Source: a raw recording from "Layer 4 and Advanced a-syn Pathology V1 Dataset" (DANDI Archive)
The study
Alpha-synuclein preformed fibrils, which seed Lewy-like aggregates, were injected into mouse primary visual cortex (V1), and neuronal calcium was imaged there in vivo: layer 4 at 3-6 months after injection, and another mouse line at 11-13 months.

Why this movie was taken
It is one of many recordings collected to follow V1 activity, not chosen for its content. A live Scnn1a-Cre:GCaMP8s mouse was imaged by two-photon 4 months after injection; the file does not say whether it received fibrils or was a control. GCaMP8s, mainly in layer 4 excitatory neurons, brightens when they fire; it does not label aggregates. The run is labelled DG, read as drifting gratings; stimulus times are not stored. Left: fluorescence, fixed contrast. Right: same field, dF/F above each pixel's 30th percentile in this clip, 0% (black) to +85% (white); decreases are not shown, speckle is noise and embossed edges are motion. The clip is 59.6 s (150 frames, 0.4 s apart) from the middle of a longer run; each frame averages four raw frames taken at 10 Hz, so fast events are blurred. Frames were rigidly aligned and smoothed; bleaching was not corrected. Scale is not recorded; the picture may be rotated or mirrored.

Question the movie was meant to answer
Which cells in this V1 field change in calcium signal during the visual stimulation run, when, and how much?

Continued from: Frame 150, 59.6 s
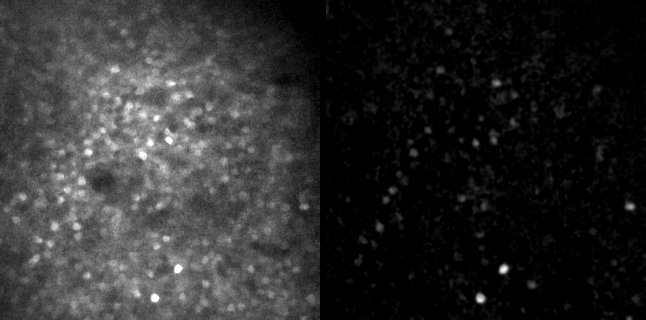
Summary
Layer 4 excitatory neurons receive thalamic and local cortical input, and their spikes raise the calcium that GCaMP8s reports. Here up to about two dozen scattered neurons carry most of the signal at once, and membership keeps changing: the pattern of active cells largely decorrelates within about 6-12 s. One cell dominates at 0.0 s; another fires abruptly at 0.4 s and stays bright beyond 5 s. Shared recruitments peak near 4.4, 12, 15.6, 28, 36.4, 48.0 and 55.6 s, separated by lulls; the deepest is near 34 s. A central neuron fires two long bouts, from 44.0 s and from 55.2 s, and two lower-field cells dominate at 59.6 s. Differing preferences, inputs or thresholds could produce this turnover.

Diffuse signal, probably pooled neuropil and out-of-focus cells, rises and falls repeatedly by 10-20%. At 36.4, 48.0 and 55.6 s somata stay sharp and more cells join, which makes shared neural activity credible. At 30.8 s no extra cells join and somata soften slightly, so its source is uncertain; mild blur also surrounds the 57.2 s surge. The largest tissue movement, at 10.8 s, barely changes this signal. In other V1 work neuropil is driven by gratings and coherent over at least 200 µm (PMC5519560), but a spontaneous-activity recording from another mouse in this dataset shows swings at least as large, so they do not mark a stimulus.

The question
The movie answers this partly. It shows which somata change and when, to about 0.4 s: the far-right and upper-left neurons at 13.6 s; right-side, lower-left, lower-central and lower-edge neurons at 31.2 s; central, right-side, left-side and lower-central neurons at 47.6 s; and the lower-field and lower-edge pair at 59.6 s. Amplitude is less certain. Strong cells reach or exceed +85%, where the display saturates, and haze, motion (worst at 10.8-12.8 s) and uncorrected bleaching alter dF/F. Decreases are hidden, and steady firing is absorbed into each pixel's baseline. Recruitment shows no clear regular period, so stimulus timing cannot be recovered from it. Without stimulus times, no response can be assigned to a grating; without treatment, none can be linked to alpha-synuclein.

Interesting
1. Adjacent neurons trade activity, as in the touching pair at 16.0-20.0 s, the left-side pair at 30.4-31.2 s and the lower-field pair at 57.6-59.2 s. They may differ in preference or threshold, or inhibition may separate them. I am fairly sure of the alternation, not of the cause. Neuropil-corrected traces aligned to grating direction, with interneuron silencing, would test this.

2. Some neurons return to activity: lower-central and right-side cells at 31.2 and 47.6 s, the lower-edge cell at 31.2 and 59.6 s, and the left-side cell in bouts near 26-30, 36-44 and 46-52 s. A repeated stimulus could recruit them, but so could spontaneous firing or behavioural state. Confidence in their identity is good, because their positions match. Stimulus logs, running and pupil records, and grey-screen runs would separate these explanations.

3. A soma upper-right of the vessel gap is among the brightest in resting fluorescence, yet rises clearly only twice, briefly and by about 50%, at 28.4 and 36.4 s; several other bright somata hardly rise at all. High expression, steady firing or impaired calcium handling could explain it. The brightness is clear; the cause is unknown. Targeted electrical recording, a calcium-independent structural label and later aggregate staining would help.

